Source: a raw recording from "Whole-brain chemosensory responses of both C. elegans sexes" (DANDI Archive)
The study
Adult C. elegans hermaphrodites and males, a NeuroPAL strain with GCaMP6s in all neuronal nuclei, were held in a microfluidic chip. Food, pheromone, odour, salt, osmotic and toxic cues were flowed past the nose in random order, each for 15 s followed by 45 s of buffer, to compare chemosensory responses across the brain between the sexes.

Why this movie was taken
It is one excerpt of one recording among many, not chosen for what it shows, so it may be uneventful. An adult male receives isoamyl alcohol 1:100 (strong odour) from 15.4 to 30.5 s, its first presentation in this recording; buffer flows before and after. Left panel: whole field, head on the right (nose up), tail on the left, mid-body out of view; green is GCaMP6s (brighter means more calcium), magenta a calcium-insensitive red marker of neuronal nuclei. Right panel: the same head enlarged 2x, GCaMP6s alone in gray. Specks along the body can be gut autofluorescence. Spinning-disk volumes, maximum projection of 23 planes, so depth is lost; 160 frames over 59.77 s (about 0.38 s apart); 0.4 µm pixels (left). Contrast is fixed; motion and bleaching are uncorrected.

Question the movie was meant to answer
Does calcium change in head or tail neuronal nuclei around the odour delivery, and if so where, when and in which direction?

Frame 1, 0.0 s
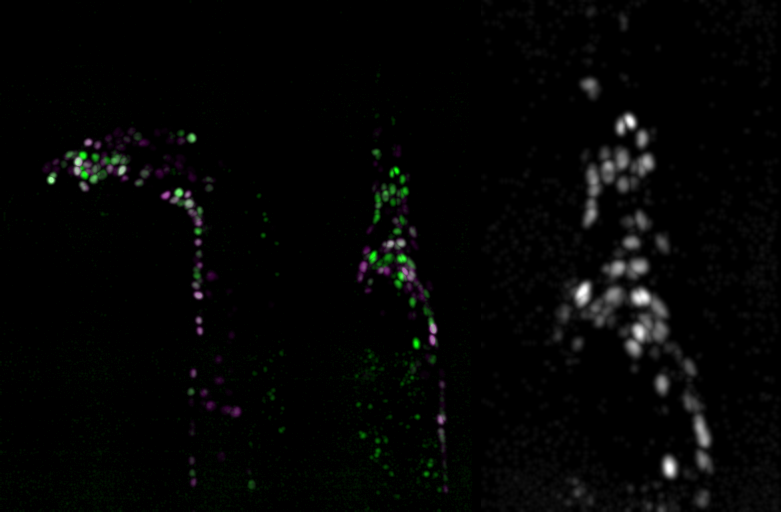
The system is an adult male's nervous system at rest in buffer, about 15 s before isoamyl alcohol reaches the nose. Neuronal nuclei form the anterior ganglion around the pharynx, then crowded ganglia further back around the nerve ring and along the ventral side, which taper into a single-file ventral cord. The tail is densely packed because male-specific neurons for the rays, cloaca and copulation join the shared circuitry.

From other work, the AWC olfactory neurons are tonically active. Isoamyl alcohol lowers their cGMP, closes TAX-4/TAX-2 channels and drops calcium, which rebounds on removal. Strong doses can also recruit avoidance neurons such as ASH, so opposite responses are possible in neighbouring cells, passing to interneurons and perhaps to the tail. GCaMP6s in the nucleus follows these changes with some lag.

At this moment, calcium signal is uneven: a close pair in the anterior ganglion, several cells in the posterior head ganglia, one isolated cell behind them and several tail nuclei are brightest, while many others are dim. That may reflect ongoing activity, but reporter expression also differs between cells, so a single frame sets only a baseline. I cannot name individual neurons here. Punctate signal in the body behind the head is probably gut autofluorescence.

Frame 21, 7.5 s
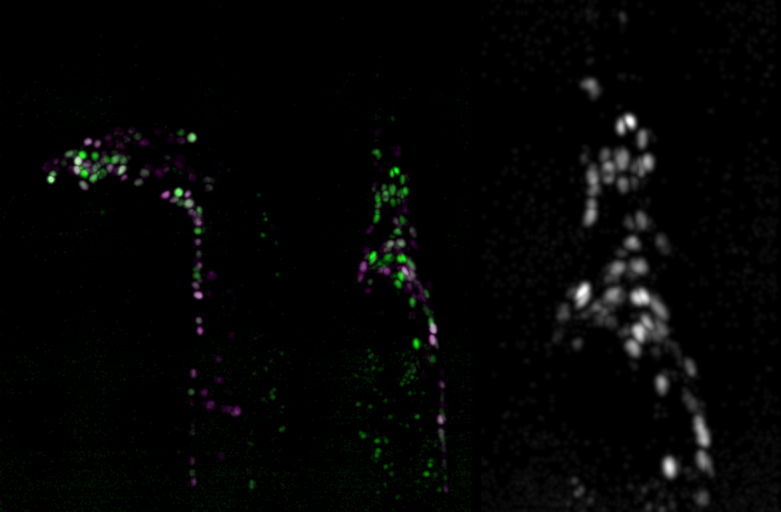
The male's nervous system is not quite at rest in buffer: a few neurons near the nerve ring drift slowly while most hold their level. The anterior-ganglion pair, the brightest posterior head cells, the isolated cell behind them and most tail nuclei stay nearly steady, which probably reflects reporter level and tonic calcium more than bursts of firing.

Two midline neighbours just in front of the brightest posterior cells lose roughly a quarter of their GCaMP signal over 7.5 s. One nucleus beside a bright neighbour further back gains about half, and a dim nucleus among the lateral ganglia starts to fade after about 5 s. The same drifts in both the midline nuclei and the fading lateral one appear in the marker described as calcium-insensitive. Tissue shift could produce that, but the head moves by far less than a nucleus width and other nuclei hold, so real calcium change is plausible.

In other recordings, immobilized worms often switch slowly between forward and reverse command states, in which groups of neurons rise and fall together. No abrupt switch has happened yet, but the baseline is already sloping, so slow changes later cannot simply be credited to odour.

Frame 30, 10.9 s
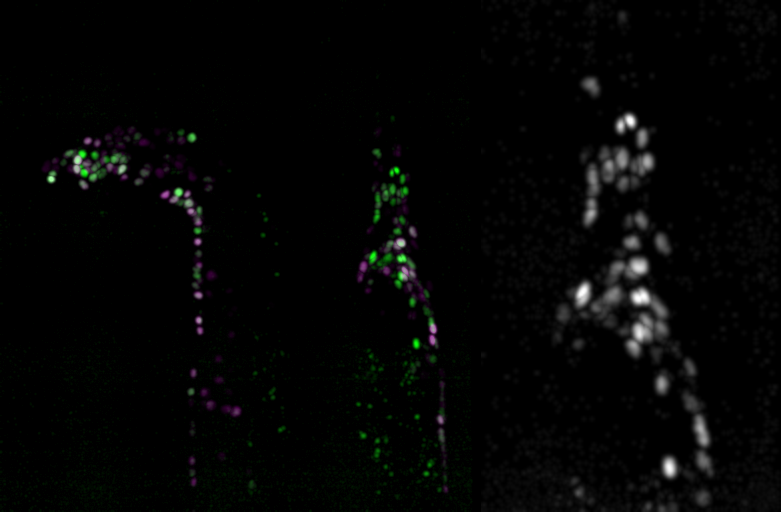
Neurons in the head and along the cord now switch state together, still in buffer and more than 4 s before the odour. A midline nucleus just in front of the brightest posterior head cells starts up at about 8 s, roughly doubles its GCaMP signal within a second or two, and stays high. An outer-edge nucleus just ahead of it rises more slowly and is still climbing at 10.9 s.

Other neurons rise or fall at the same time. In the tail-side ventral cord, two nuclei gain by more than half while cord cells between them begin to dim. In the head, a dim lateral nucleus and the midline riser's partner fade, as does a cord cell behind the head. Close neighbours move in opposite directions, and many nuclei stay level, so neither bleaching nor a field-wide focus change explains this. In other work, immobilized worms show long-lasting, opposed activity of backward-command AVA and forward-linked RME neurons (PMC13661047); this is probably such a command-state switch, though I cannot name these cells.

The marker described as calcium-insensitive changes in step with GCaMP in the same nuclei. Mixing between the two channels is a likelier reason than movement, since the head shifts by less than half a micrometre. These cells' raised signal cannot later be credited to odour.

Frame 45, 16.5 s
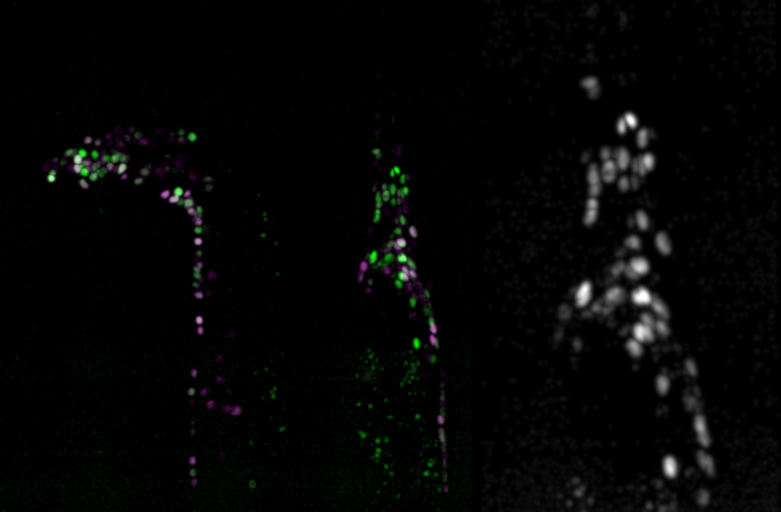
The male enters the odour pulse in the middle of a sustained, brain-wide activity state that began in buffer. The midline nucleus near the nerve ring stays on its plateau and the outer-edge nucleus climbs until about 13 to 15 s. Cord neurons on the tail side that rose with them keep gaining to two or three times their earlier GCaMP level, while opposed cord cells fall to about half. The anterior pair, the lateral bright cell and the isolated cell hold nearly level.

A faint nucleus just in front of the nerve-ring group fades from before 13 s, ahead of the odour, and fits the group that falls during this state.

Several anterior-ganglion and nerve-ring nuclei are slightly brighter by 16.5 s, but some began to rise before delivery. The flow switch also nudges the head sideways by about 0.2 µm, so tiny steps at this moment are not safe evidence of a response. Odour has had only about a second to reach the nose, and if AWC hyperpolarizes, its nuclear GCaMP would probably take seconds to dim. In other work, ASH needs about half a second to respond to 1% isoamyl alcohol (PMC8600271), so a fast ON response could appear from now on.

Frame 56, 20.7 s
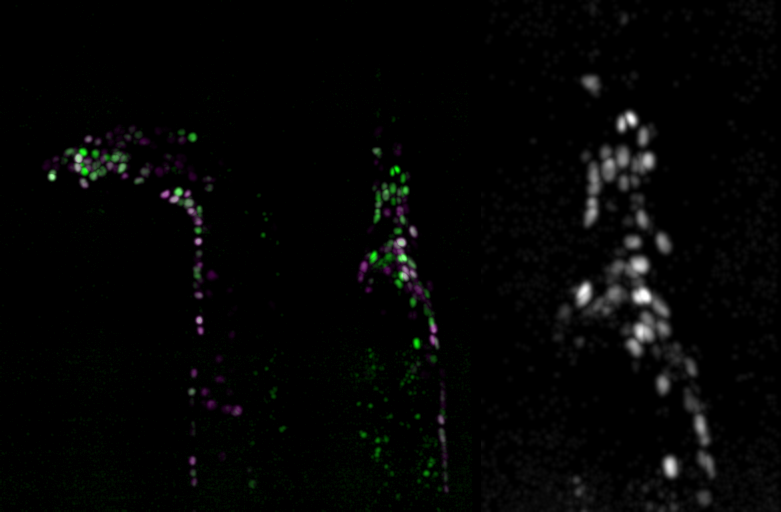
A small set of neurons switches on just after isoamyl alcohol arrives, on top of the state that began in buffer. The clearest are two nuclei side by side, one on each side of the midline, just behind the anterior ganglion. Both were nearly dark; they start up at about 16.5 s, about a second after delivery, and reach a plateau by about 18.5 to 19 s. GCaMP makes one of them faintly visible, and the rise is seven- to twelvefold in the marker described as calcium-insensitive, which here seems to carry calcium signal. Two further nuclei, one at the midline among the nerve-ring cells and one where the head ganglia taper into the cord, rise between about 17 and 19 s.

The speed, the paired position and the flat level beforehand make an odour ON response the best reading. In other work, 1% isoamyl alcohol depolarizes AWA and ASH (PMC8600271), but I cannot tell whether these are sensory cells or their partners.

Several anterior-ganglion nuclei ramp up more slowly. Some began before the odour, so for them arousal by odour and the continuing state cannot be separated. The earlier plateau cells and the opposed cord cells keep their levels.

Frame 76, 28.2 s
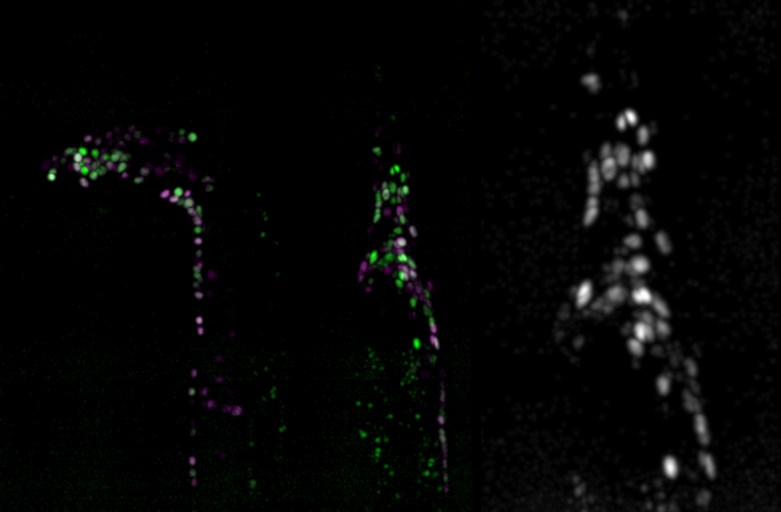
The brain-wide state and the odour-timed activity both persist through most of the second half of the pulse. The midline plateau cell and the cord nuclei that rose in buffer stay high until about 26 s and then begin to slip, and the opposed cord cells stay low.

The outer-edge nucleus that rose in buffer is one of the first to decline, losing about a sixth of its GCaMP signal by 28 s while bright neighbours hold. Because it falls from a plateau that preceded odour, this is better read as the start of that state's end than as odour-driven inhibition of an AWC-like cell.

The paired nuclei behind the anterior ganglion have not waned: they stay high throughout, as expected if a neuron keeps responding while the odour is present. Several anterior-ganglion nuclei go on climbing and are near their highest by 27 to 28 s, and one dim nucleus in the taper toward the ventral cord begins a slow rise. Gradual build-up of this kind could be sustained sensory drive, a motor-state effect, or both. The bright anterior pair, the lateral bright cell and the isolated cell still show no large change.

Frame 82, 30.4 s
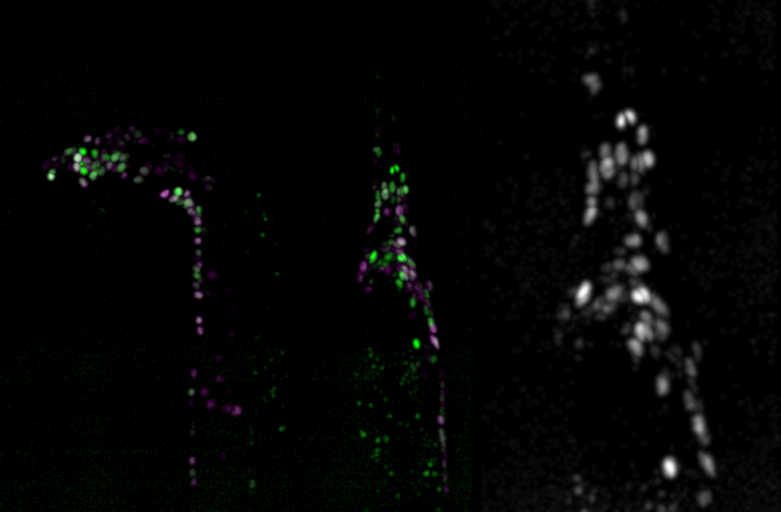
The brain-wide state that began in buffer starts to collapse in the last two seconds of odour, before buffer returns. The midline plateau nucleus loses about a fifth of its GCaMP signal between about 27 and 30 s, cord nuclei that had risen with it lose about a quarter to a third, and head and cord cells that had been suppressed begin to recover at about 29.5 s. Because this starts ahead of the switch at 30.5 s, odour removal cannot have caused it.

The two nuclei behind the anterior ganglion do the opposite: they stay on and one reaches its highest level of the pulse at about 30 s, which is why a dim nucleus becomes easier to see there. A dim nucleus in the taper toward the ventral cord also keeps rising. The pair therefore separates from the state cells and follows the odour more closely.

The isolated cell and the brightest lateral cell stay nearly level. If AWC has been held hyperpolarized, its calcium rebound should come in the following seconds, after buffer reaches the nose.

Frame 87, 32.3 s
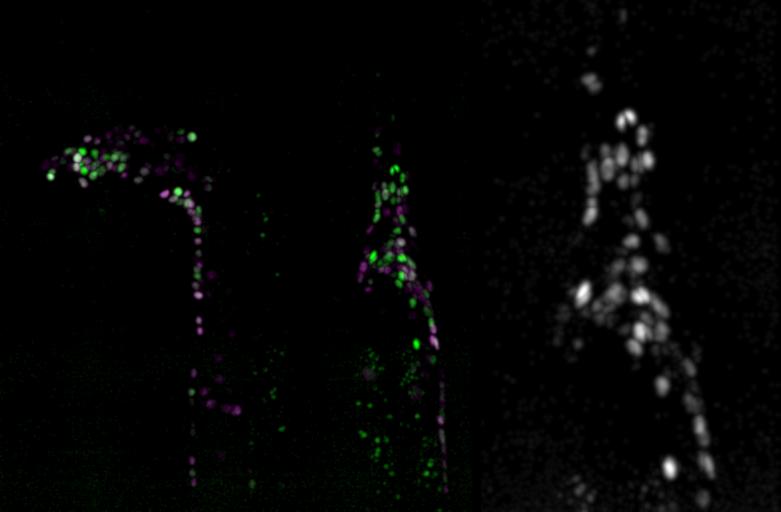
Odour removal is followed within about 1.5 s by a new event: one nucleus in the posterior head ganglia, just behind the nerve-ring group, switches on. It stayed dark in the marker described as calcium-insensitive throughout the odour, apart from a slight flicker at delivery, begins to rise between 31.2 and 32.0 s, and is already several times brighter at 32.3 s. GCaMP at this spot, where another nucleus overlaps, has barely changed. A sharp rise on removal is what an AWC-like OFF cell would do, but the rise appears mainly in the marker, and I cannot identify the cell. Tissue shift is unlikely, because neighbours do not jump with it.

The two nuclei that came on with the odour begin to fade over the same interval, as an ON response should. Meanwhile the state that began in buffer goes on ending: plateau cells fall and suppressed head and cord cells climb, a course they started before the switch.

The flow change moves the head sideways by a fraction of a micrometre, and the two cells of the bright anterior pair step in opposite directions at that moment, so small steps there are not trustworthy. Diffuse signal also pulses in the gut region behind the head at about 32 s, as a weaker pulse did near 16 s. Its cause is unclear.

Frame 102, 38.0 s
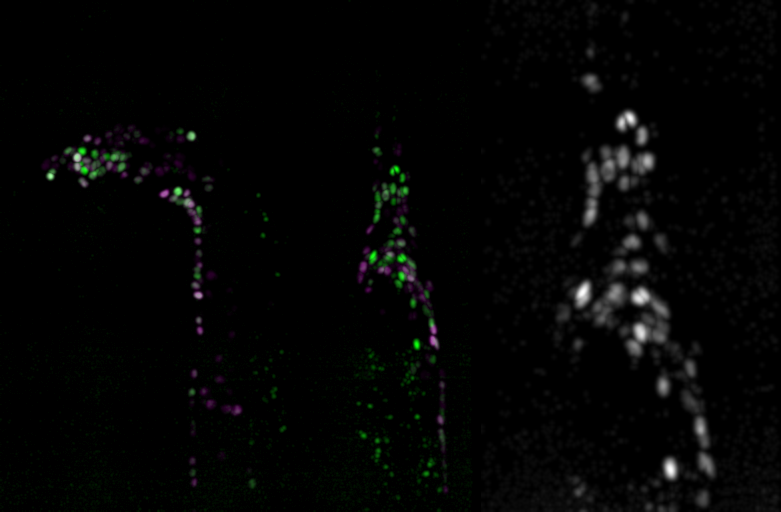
The nucleus that switched on after odour removal reaches its peak by about 33.5 to 34.5 s, roughly ten times its earlier level in the marker described as calcium-insensitive, and holds most of it at 38 s. GCaMP at the same spot rises by only about 15%, partly because a steady nucleus overlaps it. A quick rise followed by a long plateau on return to buffer fits an OFF response, as reported for AWC, though one presentation cannot prove it and the cell is unnamed.

The two odour-timed nuclei behind the anterior ganglion go dark again by about 37 to 38 s, as do the midline and taper nuclei that came on with them, completing ON responses that last about as long as the pulse plus a few seconds of decay.

The state that began before odour finishes over the same seconds. Its plateau cells, including the midline and outer-edge nuclei and the tail-side cord cells, decay, and the opposed cells in the lateral ganglia and cord recover to near their starting level. The outer-edge nucleus's continued fall therefore belongs to a group-wide change and is not an isolated drift or an AWC-like response. A nucleus just behind the anterior chain also brightens as part of the recovering group. The bright anterior pair and the isolated cell hold their levels.

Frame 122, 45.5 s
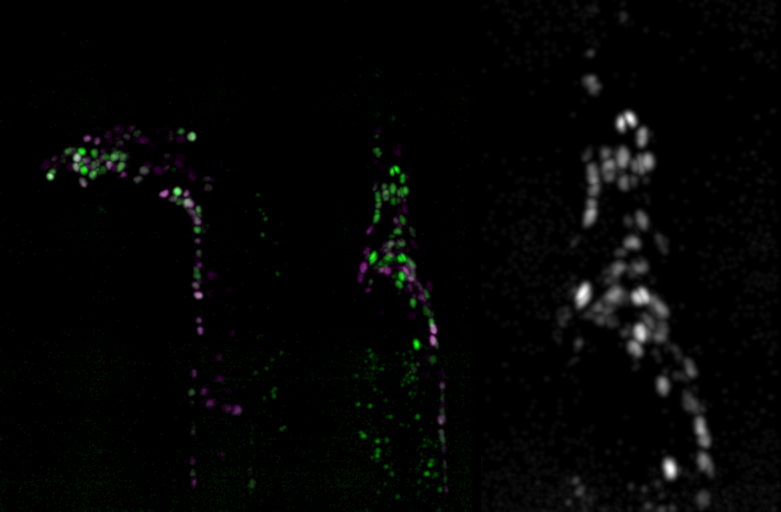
The nervous system relaxes through 15 s of washout. The nucleus that came on after odour removal declines slowly, losing about 40% of its peak in the marker described as calcium-insensitive by 45 s, while the pair that came on with the odour stays dark. Both courses are what transient OFF and ON responses would do in steady buffer.

The plateau cells of the earlier state settle below where they began, and their opposites stay up. From about 42 s the midline nucleus whose partner had formed that plateau begins to brighten in both channels, and a cord cell behind the head regains signal that it lost early on. These changes come more than 10 s after the switch and probably belong to slow motor-network dynamics.

The tail is active on its own schedule. One dim tail nucleus fires a single transient at about 39.5 s and decays within several seconds, and a bright tail nucleus dips by about a third near 42 to 43 s before partly recovering. Neither is locked to the odour. Weak fades at the lateral edge of the head ganglia are small enough for slight tissue movement or bleaching to contribute.

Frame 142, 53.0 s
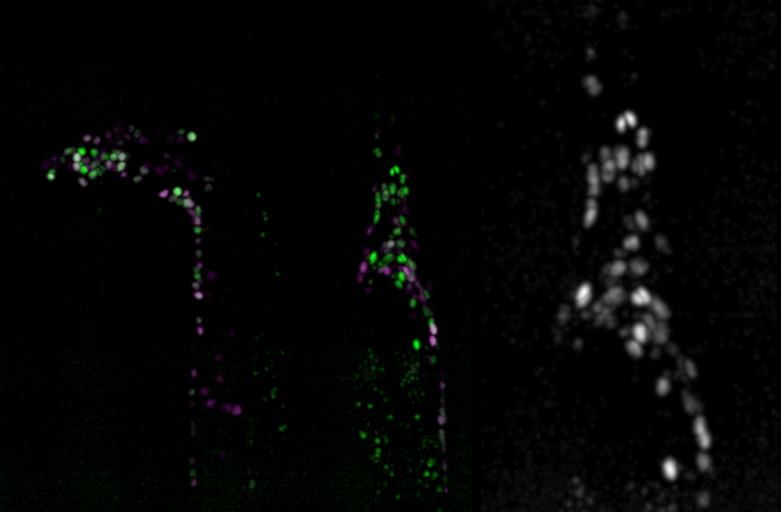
More than 20 s after buffer returned, the sensory-timed cells are nearly silent again while slow network activity continues. The nucleus that came on after odour removal halves again, to about a quarter of its peak, and the odour-timed pair stays dark.

In the tail, one nucleus at the front edge of the dense ganglion starts up at about 46 s and has gained about half in GCaMP by 52 s. A neighbour begins a fast rise at about 52 s, which is why the second marker looks stronger there at the end. The GCaMP channel rises with it, so this is probably real activity. Both come too late to be tied to odour removal.

In the head, the midline nucleus that began to brighten near 42 s keeps rising, and the cord cell behind the head is back close to its starting level. Recovery in the absence of any stimulus argues against bleaching and fits neurons returning toward their pre-switch state.

The diffuse signal in the gut region pulses again at about 47 to 49 s. Pulses near 16, 32 and 47 s repeat about every 16 s and the last follows no flow change, so a body rhythm, perhaps gut calcium, is likelier than a response to odour.

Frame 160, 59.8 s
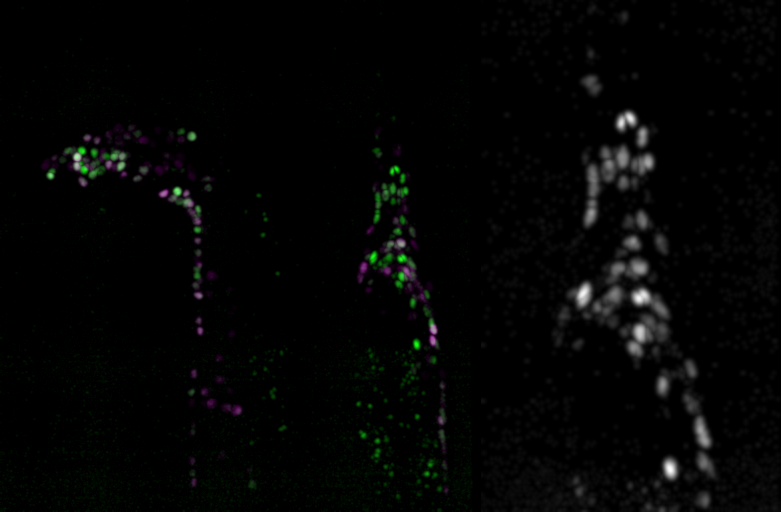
A second switch of the motor-linked network begins just as the recording ends. From about 58.6 s the midline nucleus that led the first switch nearly doubles its GCaMP signal, the outer-edge nucleus turns up with it, and tail-side cord cells from the same group start to climb. Lateral head nuclei that had recovered after the first episode fall, some of them already from about 57 s. The same groups move in the same directions as at about 8 s in buffer, so a repeated network state explains this far better than a depth shift. The marker described as calcium-insensitive moves with GCaMP in these cells, as it did before.

The front-edge tail nucleus and its neighbour pass their peaks and decline. The anterior pair, the lateral bright cell and the isolated cell hold nearly level, and the odour-timed pair and the post-odour nucleus stay low.

Overall, the largest coordinated change began before the odour and another starts long after it, so it is spontaneous. A few cells do follow delivery: a pair that comes on about 1 s after onset and goes dark after removal, and one nucleus that comes on about 1.5 s after removal. They are candidate ON and OFF responses, not proven ones, because there is one presentation and they show mainly in the nominal marker.

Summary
In an adult male, sensory neurons in the head pass chemical cues to nerve-ring interneurons, which act on ventral cord and tail circuits. From other work, isoamyl alcohol hyperpolarizes tonically active AWC with a rebound on removal, and at 1% also depolarizes AWA and ASH (PMC8600271).

Two kinds of activity appear here. The larger is a spontaneous network state. At about 8 s, in buffer, a midline nucleus near the nerve ring roughly doubles its GCaMP signal; an outer-edge nucleus and several tail-side cord cells rise with it, while other head and cord cells fall. About a quarter of GCaMP-visible nuclei follow this group, in both head and tail, and about a tenth oppose it. It begins to end at about 26 to 29 s, before odour removal, is largely over by 38 s, and starts again at about 58.6 s. The smaller kind follows the odour (15.4 to 30.5 s): two nuclei flanking the midline behind the anterior ganglion come on at about 16.5 s and are dark by about 38 s, and one nucleus behind the nerve-ring group comes on at about 31.5 to 32 s and decays over 20 s. The anterior pair, the brightest lateral cell and the isolated cell stay nearly level.

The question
Yes, calcium probably changes in a few head nuclei around the odour, with a pair up about 1 s after onset and a single nucleus up about 1.5 s after removal. No tail change is clearly locked to it; tail transients at 39 to 55 s come too late. Most change in head and cord is the state that began before the odour, so those rises and falls are not responses.

The main limit is the labels. The marker described as calcium-insensitive changes more than GCaMP in the same nuclei: the odour-timed pair rises seven- to twelvefold in it and the post-odour nucleus about tenfold, against a GCaMP rise of about 15% for the latter. In most changing nuclei the GCaMP swing is roughly a tenth of the marker's, and three other recordings of this dataset show a similar proportion. Opposite changes in neighbours and head shifts below half a micrometre argue against movement. Heavy mixing or exchange of the two channels is my guess; the raw data must settle it. One presentation cannot exclude chance timing.

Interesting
First, the nucleus that switches on after removal behaves like an AWC-type OFF cell: flat during odour, quick rise, slow decay. Confidence is moderate that the event is real and timed to removal, low on identity. NeuroPAL identification and repeated presentations would test it.

Second, the pair that comes on at onset behaves like an ON response lasting as long as the odour. Two other males given the same odour also have nuclei that rise soon after onset, though I cannot match the cells. Confidence is moderate. Compare buffer-only switches, because the flow change moves the head by about 0.2 µm.

Third, the same head and cord groups switch together at 8 s and again at 58.6 s. This could be a command state, since backward-command AVA and forward-linked RME neurons are opposed and long-lasting in other work (PMC13661047). Confidence is high for the coordinated switch, low for its motor meaning; naming AVA and the cord cells would decide.

Fourth, diffuse signal in the gut region pulses near 16, 32 and 47 s. The last pulse follows no flow change, so a body rhythm is likely. A longer stretch of the recording would show whether it persists.

